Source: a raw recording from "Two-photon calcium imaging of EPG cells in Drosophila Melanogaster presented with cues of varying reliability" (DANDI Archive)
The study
The authors image EPG neurons, the head-direction (compass) cells of the Drosophila central complex, while flies receive direction cues of varying reliability (a visual stripe, wind, or both), asking how cue reliability shapes the heading signal and how cues are combined and learned.

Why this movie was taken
It is one of many recordings across flies and cue conditions. A head-fixed adult female (fly 39, 60D05/GCaMP7f) walks on an air-supported ball. A bright stripe is the only cue, in closed loop (it moves with the fly's turns), after a block pairing stripe and wind. GCaMP7f brightens with calcium. The protocerebral bridge runs across the frame; each half maps the full circle of directions. Top: two-photon fluorescence, mean of 12 planes, so depth is lost. Bottom: rise above each pixel's 20th percentile in this clip, so steady signal is removed and leftover movement can appear. 183 frames, about 0.33 s apart (3 volumes averaged), 0 to 59.5 s; in-plane motion corrected, smoothed, fixed contrast; may be rotated or mirrored; scale not recorded. Recorded heading (cumulative degrees): 0 at 0 s, 16 at 3 s, -25 at 7.5 s, -31 at 18 s, 13 at 24 s, -31 at 39 s, then -31 to -35.

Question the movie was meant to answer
How is calcium activity distributed along the bridge over time, and how does it relate to the fly's heading when only the stripe is available?

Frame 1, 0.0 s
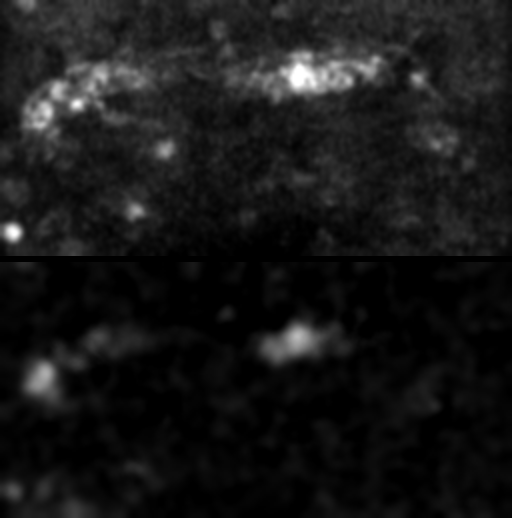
EPG neurons form the fly's compass: each has its dendrites in one wedge of the ring-shaped ellipsoid body and sends an axon to one glomerulus of the protocerebral bridge, the structure filmed here. In other work, recurrent excitation and broad inhibition restrict activity to a single bump on the ring. Because neighbouring wedges project to opposite halves of the bridge, that bump appears here twice, about half a bridge apart, and both copies shift in the same direction as the fly turns. Self-motion signals push the bump, while visual ring neurons anchor it through inhibitory synapses that can be relearned. With only the stripe now available, after pairing with wind, the experiment asks how firmly that cue holds the heading signal.

At the start, GCaMP7f reports two active EPG populations: one at the outer end of one half, the other in the medial part of the opposite half, spaced as two copies of one heading should be. Weaker activity extends medially from the outer patch, so that copy is not sharply confined. The remaining axon terminals show fainter fluorescence, probably resting indicator signal and low activity. Compact spots away from the bridge may be somata or neurites. One frame cannot show which heading this pattern represents, since the offset between bump and stripe differs among flies.

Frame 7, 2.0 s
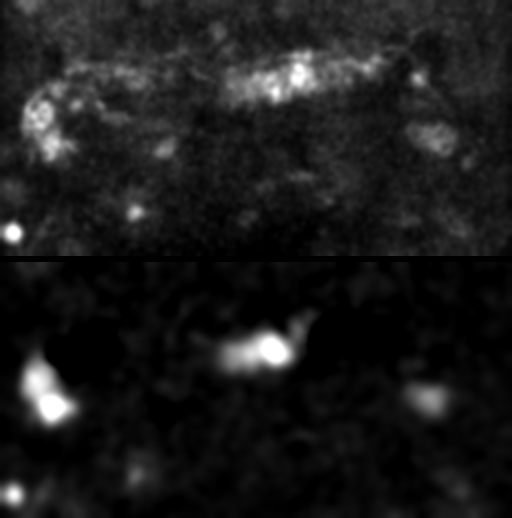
The EPG compass sharpens its bump and shifts it along the bridge, mostly within about 0.7 s at the end of this interval. Activity first spreads medially through one half and broadens in the other, then returns toward its starting distribution. After 1.3 s, one copy intensifies and moves to the outer tip of its half, while the other moves medially, so both travel in the same direction. The terminals they leave dim. A third patch then appears at the outer end of the opposite half. It is probably the bump wrapping around, since that half's medial and outer ends represent neighbouring directions on the ring. A probable soma well away from the bridge, on the side of the newly active outer tip, brightens at the same time, so its neuron may belong to the recruited population.

Recorded heading rises to 10° by 1.5 s and 16° by 3 s, so the fly is turning as the bump moves, and the turn probably drives the shift. In other work, PEN neurons push the bump during turns [PMC5440168], while Δ7 neurons help suppress activity elsewhere; either could contribute here. The narrower, stronger signal suggests more concentrated activity, although GCaMP7f kinetics smooth its timing.

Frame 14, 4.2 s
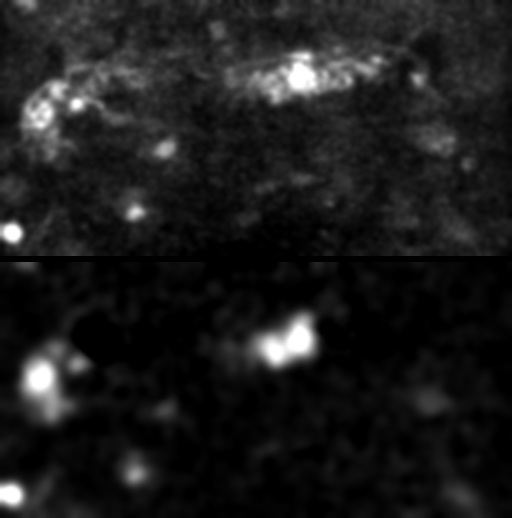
The EPG bump reverses and travels back along the bridge, more gradually than it arrived. Activity peaks at its displaced position around 2.3 s. In one half the medial-most terminals dim from 2.6 s while the next ones outward brighten; in the other, the outer tip holds until about 3.3 s, then loses calcium to the neighbouring, more medial terminals by 4.2 s. Both copies therefore still move together. The third patch at the far outer end fades as the medial edge beside it on the ring dims, which supports the wrap-around interpretation.

The terminals hand activity over by overlap: old and new terminals are active together before the old ones fade. This probably reflects excitation passing to neighbouring EPG neurons, with GCaMP decay prolonging the overlap. Heading swings from 16° at 3.0 s to -4° at 4.5 s, so a return turn probably drives most of the reversal. Self-motion and the moving stripe would both push the bump this way, so their contributions cannot be separated.

The probable soma that brightened as the bump arrived stays near its maximum, as expected if its neuron fires with the population at the outer tip and its somatic calcium clears slowly.

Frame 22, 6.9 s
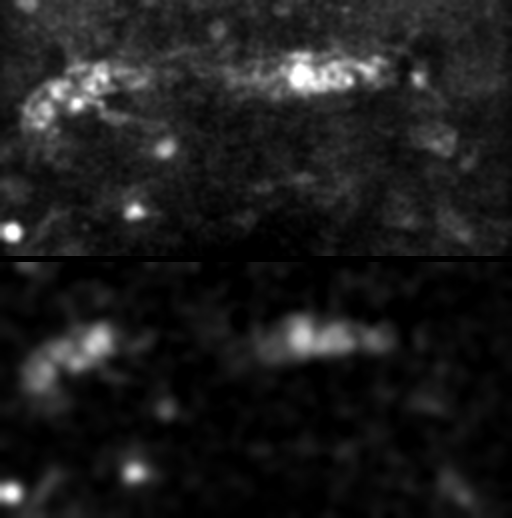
The EPG bump first slips partway back, then swings quickly the other way, past its 4.2 s position. Until about 5.9 s it weakens and edges toward its earlier displaced position: one copy regains the outer tip of its half, the other spreads medially in the opposite half, and the wrap-around patch at the far outer end strengthens. Between 5.9 and 6.5 s the pattern reverses. Calcium spreads medially from the outer tip in one half and outward in the other, while the wrap-around patch fades; by 6.9 s both copies have moved further.

Heading barely changes between 4.5 s (-4°) and 6.0 s (-5°), then falls to -25° by 7.5 s. The late swing therefore probably follows a turn of about 20°, while the earlier slip has no net turn behind it and may be drift in a weakened network, unless the fly turned and returned between samples. The bump is now broader, with old and new terminals active together and lower peaks, but the bridge's summed activity is about what it was at 4.2 s. The signal is thus spread out rather than lost. Fast movement blurred by volume averaging and GCaMP7f decay could explain this, as could a less concentrated heading signal; a settled bump would distinguish them.

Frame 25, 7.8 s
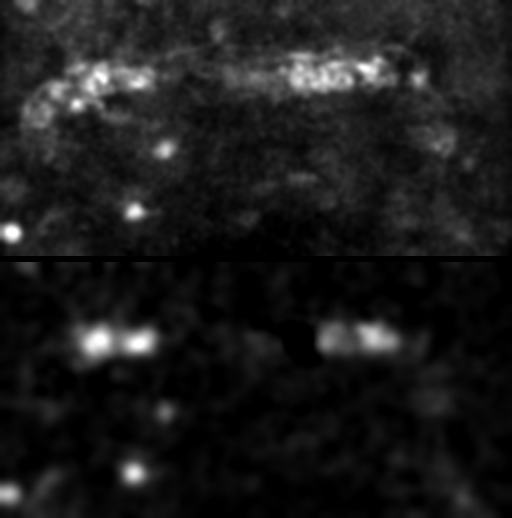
The EPG bump completes its swing and settles as a compact pair of copies, which helps resolve the question left at 6.9 s. At 7.2 s old and new terminals are still active together. By 7.5 s calcium has largely left the outer tip of one half for more medial terminals, while in the other half it has moved outward from the medial terminals. Both copies thus continue in the same direction, then barely move by 7.8 s, when each occupies about two neighbouring patches.

The earlier breadth was therefore probably mostly movement blur and GCaMP7f decay, rather than lasting loss of a concentrated heading signal. Recurrent excitation and inhibition, perhaps through Δ7 neurons, could sharpen the bump once the push stops. Heading reads -25° at 7.5 s, consistent with a turn ending about then. The vacated medial terminals are at their low level for this clip but retain raw fluorescence, so baseline subtraction may exaggerate their silence.

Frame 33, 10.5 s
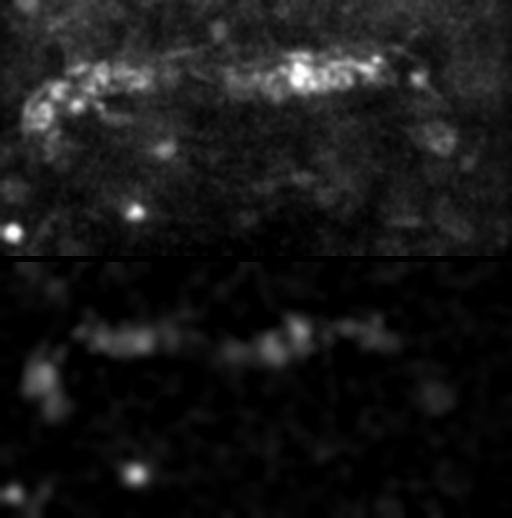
The EPG bump first fades in place, then loses its compact shape. From 7.8 to 9.2 s both copies dim with little displacement. By 9.5 s calcium rises at the outer tip of one half and in the medial terminals of the other, and by 10.5 s these rival or exceed the weakening old patches. A compact spot below the bridge dims alongside the copies and may be the soma of a participating neuron.

The early fade probably reflects reduced drive. Heading reads -21° at both 9.0 and 10.5 s, so the fly had stopped turning and may have stopped walking; in other work, bump strength rises with turning and forward speed [PMC5440168]. The later spread likewise has no net turn behind it, so it probably arises within the network, perhaps because inhibition no longer enforces a single compact bump. A low-activity gap separates old from new patches, but the terminals there keep high raw fluorescence, and baseline subtraction can hide persistent activity in them. One broad, weak bump and a split bump therefore both remain possible.

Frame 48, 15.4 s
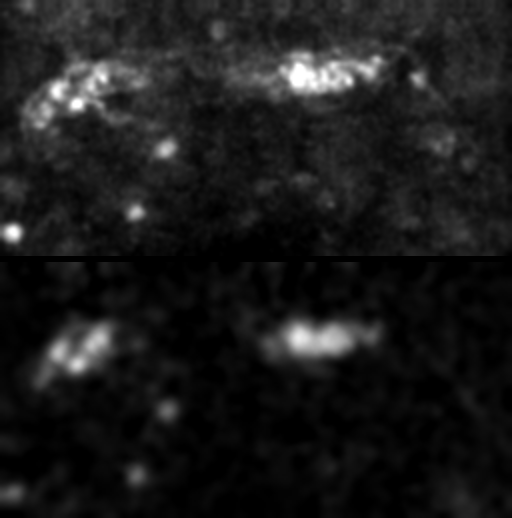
The EPG network gathers back to its earlier place, falls quiet over about 4 s, then rebuilds a strong, compact bump within a second. From 10.5 s the outer-tip patch fades first, and by 11.8 s activity is weak but again lies over the terminals the bump held before it spread. This remnant then fades in place, and by 14.4 s little calcium remains above baseline anywhere along the bridge. By 15.4 s two copies stand out again, between the patches active at 10.5 s: one just inside the outer tip of one half, the other between the medial and outer terminals of the opposite half.

The fade is too slow to be GCaMP7f decay alone, so firing probably declined. Heading reads -21° at every sample from 9.0 to 13.5 s, which fits a fly standing still, although ball speed itself is not given. The bump returns as heading moves again, to -17° at 15.0 s, so renewed walking probably supplied the drive, with recurrent excitation and inhibition re-forming the bump. It re-forms displaced in the direction linked to positive turns, as this small turn predicts. A weak bump below the subtracted baseline may have survived the lull.

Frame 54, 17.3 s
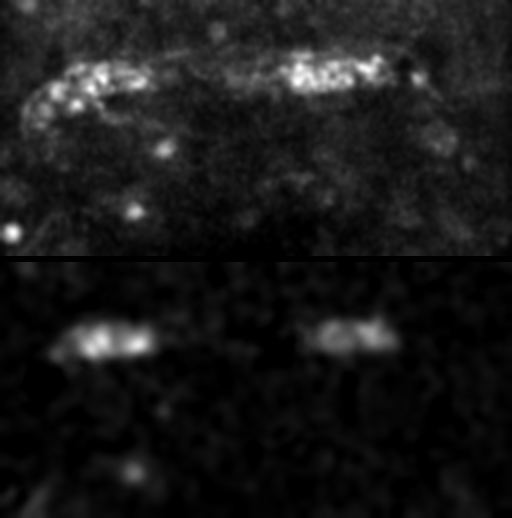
The EPG bump moves again, in the direction it took during the swing toward -25°, and in steps rather than as a smooth glide. At 15.7 s one copy extends medially into a new group of terminals, but this extension weakens by 16.7 s, when that copy is compact again. Between 17.0 and 17.3 s the medial terminals brighten strongly, while the opposite copy settles nearer its outer end. Outer terminals in the first half and medial terminals in the second have dimmed, so both copies still travel together.

A probable soma below the bridge brightens until about 16.0 s, then fades to near baseline by 17.0 s, as expected if its neuron belongs to the population the bump is leaving.

Heading goes from -17° at 15.0 s to -21° at 16.5 s and -31° at 18.0 s, so a turn of the appropriate sign is under way and probably drives the shift. The pattern now resembles the one that settled around 7.8 s, when heading was near -25°. Bump and heading have thus returned together to similar values after the lull, consistent with the stripe having preserved or restored their offset.

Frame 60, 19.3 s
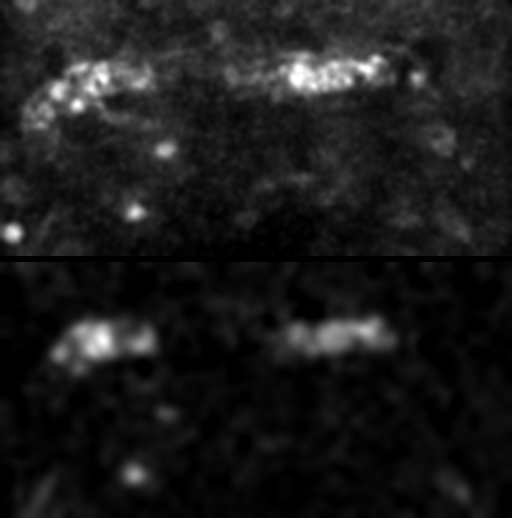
The EPG bump holds its position for about 1.7 s, then begins to spread back in the opposite direction. From 17.3 to 19.0 s both copies stay over the same terminals, changing mainly in brightness and peaking near 18.3 s, so recurrent excitation and the stripe probably sustain the bump there.

By 19.3 s one copy extends slightly toward the outer tip of its half and its medial terminals dim, while the other recruits more medial terminals. The old patches remain active, so this is a broadening rather than a completed shift. The probable soma that faded by 17.0 s faintly brightens again, as expected if its neuron is being re-recruited.

The fly's heading is not constant here: it reads -31° at 18.0 s and -2° at 19.5 s. Because the bump stays put until 19.0 s, most of this 29° turn may fall late in that window; if it began earlier, the bump lagged it. Only the last frame shows the broadening, but the two copies agree in direction, and it matches the sign of the turn.

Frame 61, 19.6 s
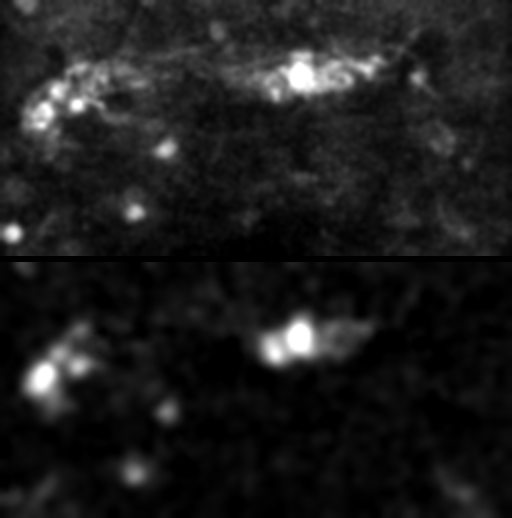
The EPG compass completes the shift that was only beginning at 19.3 s, carrying its bump to new terminals within a single 0.33 s step. Calcium now peaks at the outer tip of one half and in the medial terminals of the other, so both copies have moved in the same direction. The first copy's former medial terminals fall to near baseline, while the other leaves a weak trail in its outer terminals. The breadth at 19.3 s was therefore probably a handover in progress, rather than a lasting loss of focus.

So rapid a loss of signal suggests that EPG firing stopped abruptly, probably as inhibition followed the moving peak; the trail may be residual GCaMP7f decay. The re-recruited probable soma brightens further, supporting its membership in the newly active population. Heading goes from -31° at 18.0 s to -2° at 19.5 s, so a fast turn is the likely driver; the samples are too far apart to tell whether the bump follows it at once or with a lag.

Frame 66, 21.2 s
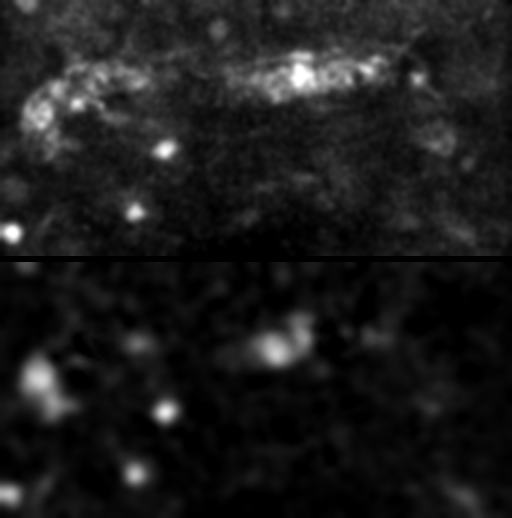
The EPG bump locks into its new position, then weakens and edges onward in the same direction. By 19.9 s the trail in the vacated terminals is gone, fitting residual GCaMP7f decay, and both copies stay strong and compact through 20.3 s. They then dim, and by 21.2 s one copy's peak has passed to more medial terminals as its former peak fades sharply, while the other keeps its outer-tip peak but with relatively more weight at the extreme end.

Faint activity now also appears in the first half's medial terminals and the opposite half's outer ones. These are the terminals the bump held until 19.0 s, so weak reactivation of the old place is at least as likely as wrap-around. The far outer end beyond them, which lit strongly at 2.0 s, is only faintly active. A probable soma below the bridge keeps brightening as the copies dim, perhaps because its neuron is not in the peak population, or because somatic calcium lags.

Heading changes only from -2° at 19.5 s to 1° at 21.0 s. Slow positive turning could explain the small onward shift; reduced walking drive or weaker inhibition could explain the dimming and spread.

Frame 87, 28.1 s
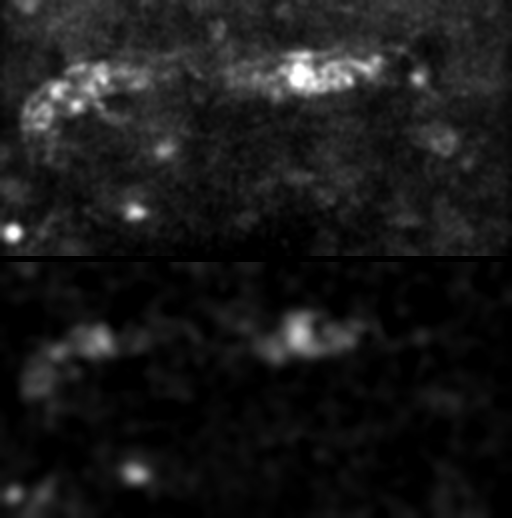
The EPG network regains a strong, compact bump, then starts to move it back while activity wanes. Around 22.2 s both copies dim, one leaning toward the extreme outer end of its half. By 23.5 s both are brighter, and by 24.2 to 24.8 s they are strong over the outer tip of one half and the medial terminals of the other. The far outer end of the opposite half stays weakly active until about 24.5 s, as wrap-around predicts when the bump sits this far along. Heading climbs from 3° at 22.5 s to 13° at 24.0 s, and the bump lies near where it was when heading read 16° at 3 s, which supports a fairly stable bump–heading offset.

By 25.8 s one copy spreads medially and the other outward, as heading falls to -2° at 25.5 s. This partly reverses by 26.8 s, with heading at 0° at 27.0 s, then resumes in a dimmer, broader bump by 28.1 s, with heading on its way to -7° at 28.5 s. Small turns therefore probably drive these shifts.

The probable soma near the bridge that was bright at 21.2 s goes dark by 22.2 s, brightens again at about 25.5 to 27.1 s, and is dark at 28.1 s. It is dark while the bump sits at its extreme place and bright as the bump first passes through intermediate terminals, so its neuron may belong to those, although its fading by 28.1 s does not fit simply.

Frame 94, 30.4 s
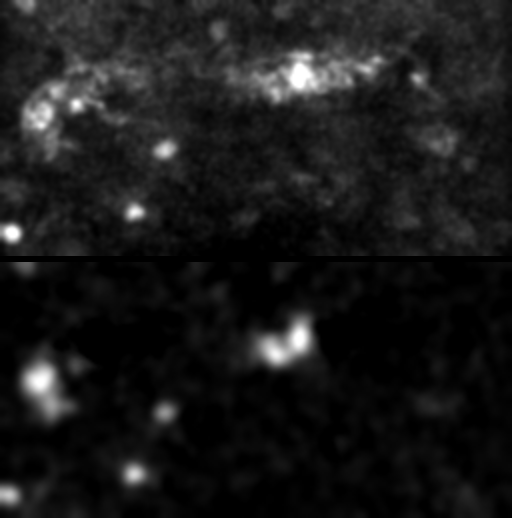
The EPG network gathers its dim, spread-out activity back into a strong, compact bump, reversing the movement that was under way at 28.1 s. Until 28.8 s the change is slow: calcium in one half starts shifting from the medial terminals toward the outer tip. By 29.4 s that tip is strongly active and the more medial terminals are near baseline, while the opposite copy has lost its outward extension and brightened medially. Both copies then largely hold, with only a slight further lean in the same direction by 30.4 s.

The bump is thus back near its 24.8 s position. Heading rises from -7° at 28.5 s to 6° at 30.0 s, so a return turn of about 13° probably drives the recovery, with self-motion and the moving stripe pushing the bump the same way. The accompanying rise in strength fits renewed movement.

A probable soma below the bridge brightens from 29.4 s, after the bump has passed through the intermediate terminals; a neighbouring one stays bright throughout and does not track the shift.

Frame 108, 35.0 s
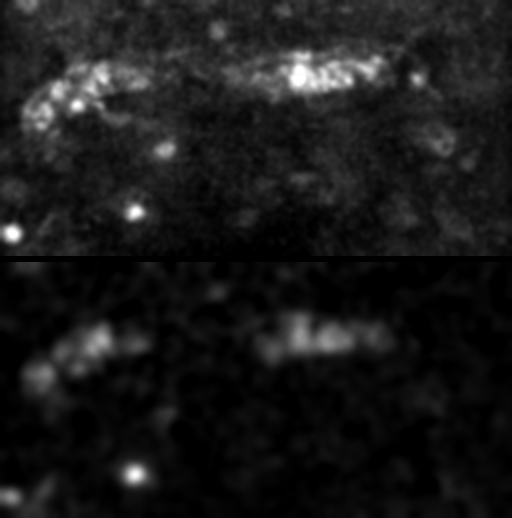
The EPG bump makes two moves away from the position it regained at 30.4 s: the first is abandoned, while the second shifts its weight to new terminals. By 32.0 s activity spreads medially from the outer tip in one half and outward in the other, with the old peaks still strong. This extension fades, and by 33.3 s both copies are compact at their former position. They spread the same way by 34.3 s, and by 35.0 s the old peaks have weakened and the more medial and more outward terminals match or exceed them.

This is the direction of the earlier swing to -25°, and heading moves with the expected sign. It falls from 6° at 30.0 s to -2° at 31.5 s, is still -1° at 33.0 s, and reaches -8° at 34.5 s. The second move therefore probably follows a turn. The first also accompanies a small turn, but the bump goes back without a matching return in the samples, so transient spread may contribute. The bump is now broad, with lower peaks, which fits a handover in progress.

The probable soma that brightened at 29.4 s fades by 33.3 s while the bump is back in its old place, so it does not simply belong to that population.

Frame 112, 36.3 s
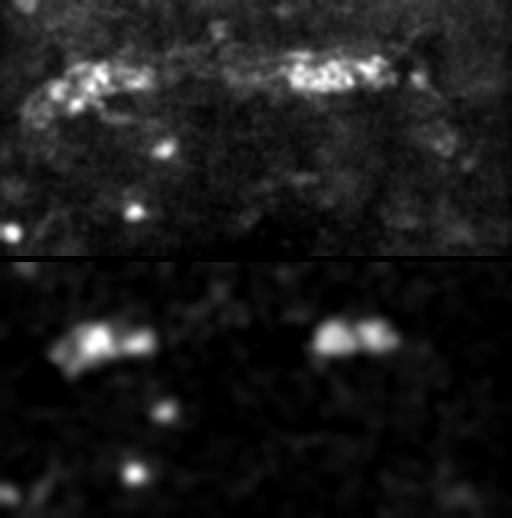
The EPG compass completes the move it was making at 35.0 s and then strengthens its bump, so the dim, broad pattern was probably mostly a handover in progress. From 35.3 s calcium grows in the medial terminals of one half and the outer terminals of the other, while the outer tip and medial terminals behind them fade. By 36.0 s both copies are compact, and by 36.3 s they brighten with little further displacement. This transfer takes about a second, slower than the single-step shift at 19.6 s.

Heading falls from -8° at 34.5 s to -17° at 36.0 s, so a turn probably pushes the bump, more gently than the 29° swing around 19 s. Recurrent excitation and walking drive could then have strengthened it. The bump's position matches those around 7.8 and 17.3 s, when heading was about 5 to 10° more negative. The offset is therefore roughly, but not exactly, preserved with only the stripe available.

A probable soma below the bridge brightens from 35.3 to 36.0 s as the bump passes through the intermediate terminals; its brighter neighbour stays nearly constant.

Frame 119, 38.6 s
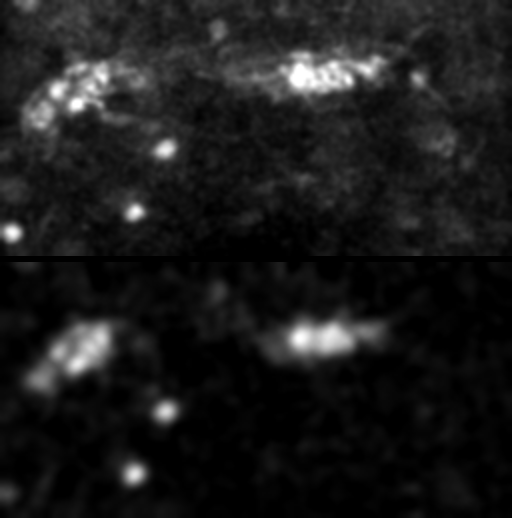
The EPG bump holds for about 0.7 s, then moves back along the bridge, in the direction linked earlier to turns toward positive headings, although the fly is turning the other way. Until 36.9 s both copies keep their places. From 37.3 s the medial terminals of one half lose calcium, falling near baseline by 38.6 s as that copy extends toward the outer tip. The opposite copy responds later: its medial edge brightens at 38.2 s and strengthens by 38.6 s, while its outer terminals dim. The strongest part of the shift is confined to this last frame.

Heading reads -19° at 37.5 s and -31° at 39.0 s. A turn of that sign should have pushed the bump further medially in the first half, so the samples do not support a return turn as the cause, unless a brief one fell between them. Drift within the ring, or unevenly falling drive, is the better reading, and the roughly stable offset seen at 36.3 s is loosening.

The probable soma below the bridge stays bright, so its recent brightening does not clearly assign it to the population recruited then.

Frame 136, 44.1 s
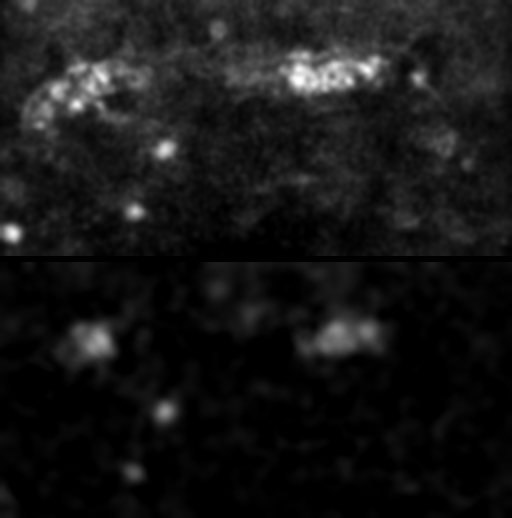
The EPG bump swings back and forth and gradually weakens, although the fly's recorded heading is nearly constant. By 39.6 s both copies have reversed their 38.6 s shift: calcium concentrates medially in one half, while the opposite copy gives up its medial edge and moves outward. From 40.5 to 42.2 s they travel the other way, one dimming as it reaches back to the outer tip, the other peaking in its medial terminals. By 43.2 s they return, and at 44.1 s they are compact but dim near their 39.6 s places.

Because heading stays between −31° and −35° from 39 s, turning is an unlikely cause of these later shifts, and drift now looks the better reading. The fly may be walking little, lowering drive so that the bump wanders within the ring, while the stripe perhaps draws it back without holding it firmly.

The probable soma nearer the bridge nearly disappears by 40.5 s and is bright again by 42.2 s, but stays bright as the bump moves away, so it remains unassigned.

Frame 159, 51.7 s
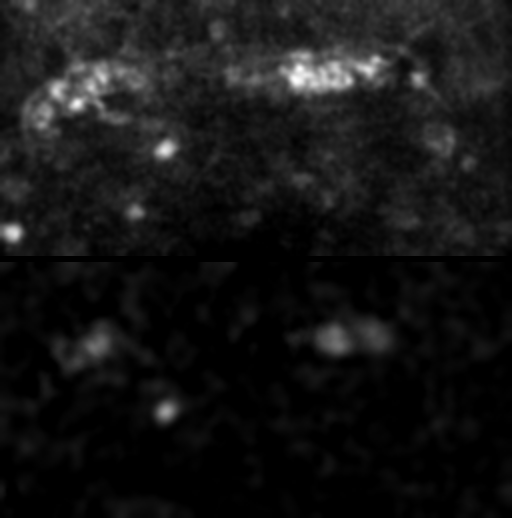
The EPG network weakens almost to silence, then recovers its bump in almost the same place. Both copies hold their 44.1 s positions while fading, and by 47.7 s only faint calcium remains above baseline. Even then it lies over the same terminals, and the strongest of them has recovered by 48.1 s. By 49.0 s both copies are broad, reaching toward the outer tip in one half and the medial terminals in the other. They strengthen by 50.3 s, then by 51.7 s dim and lose most of these extensions.

Heading stays between -32° and -34° throughout, so turning cannot explain the fade; falling and returning walking drive is a likelier cause. Because weak activity stays in place through the brief low point, the bump probably survived at reduced firing, so its return there need not mean that the stripe re-anchored it. The broadening could mean that inhibition had not yet confined it, or that it drifted.

The probable soma nearer the bridge is nearly silent by 46.8 s, while both copies remain visible, and returns by 50.3 s, after they recover. It may follow the network's overall drive with a lag, or belong to another neuron; its neighbour fades and does not recover.

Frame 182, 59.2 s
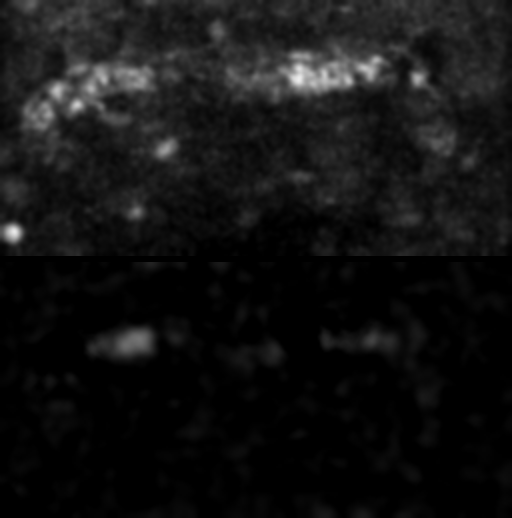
The EPG network fades again, and this time its bump moves to a new place as it does so, although the fly barely turns. From 53.0 s one copy spreads medially. Its old terminals and their partners in the opposite half fade, and by 54.3 s the pattern is faint and scattered. The medial terminals strengthen again from 54.6 s, while the rest of the bridge is at its weakest, and by 55.6 s they dominate, with only a faint partner near the outer terminals of the other half. Both dim at 56.6 s, then strengthen in these places by 57.9 s and largely hold to 59.2 s.

Both copies have moved in the direction of the earlier swing to -25°, yet heading stays near -34° to -35°, so no recorded turn pushes them. Because the new patch grows before the old one is gone, this looks more like a slow handover in a weakly driven network than silence followed by a restart. Drift is one explanation. Re-anchoring is another, since the new place is about as close to where the bump sat at -31° around 18 s as its 51.7 s place was, on the other side. The weaker copy may be partly hidden by baseline subtraction.

The probable soma nearer the bridge goes silent by 55.6 s and does not recover with the bump, so it does not simply follow overall drive; its neuron may belong to the population left behind.

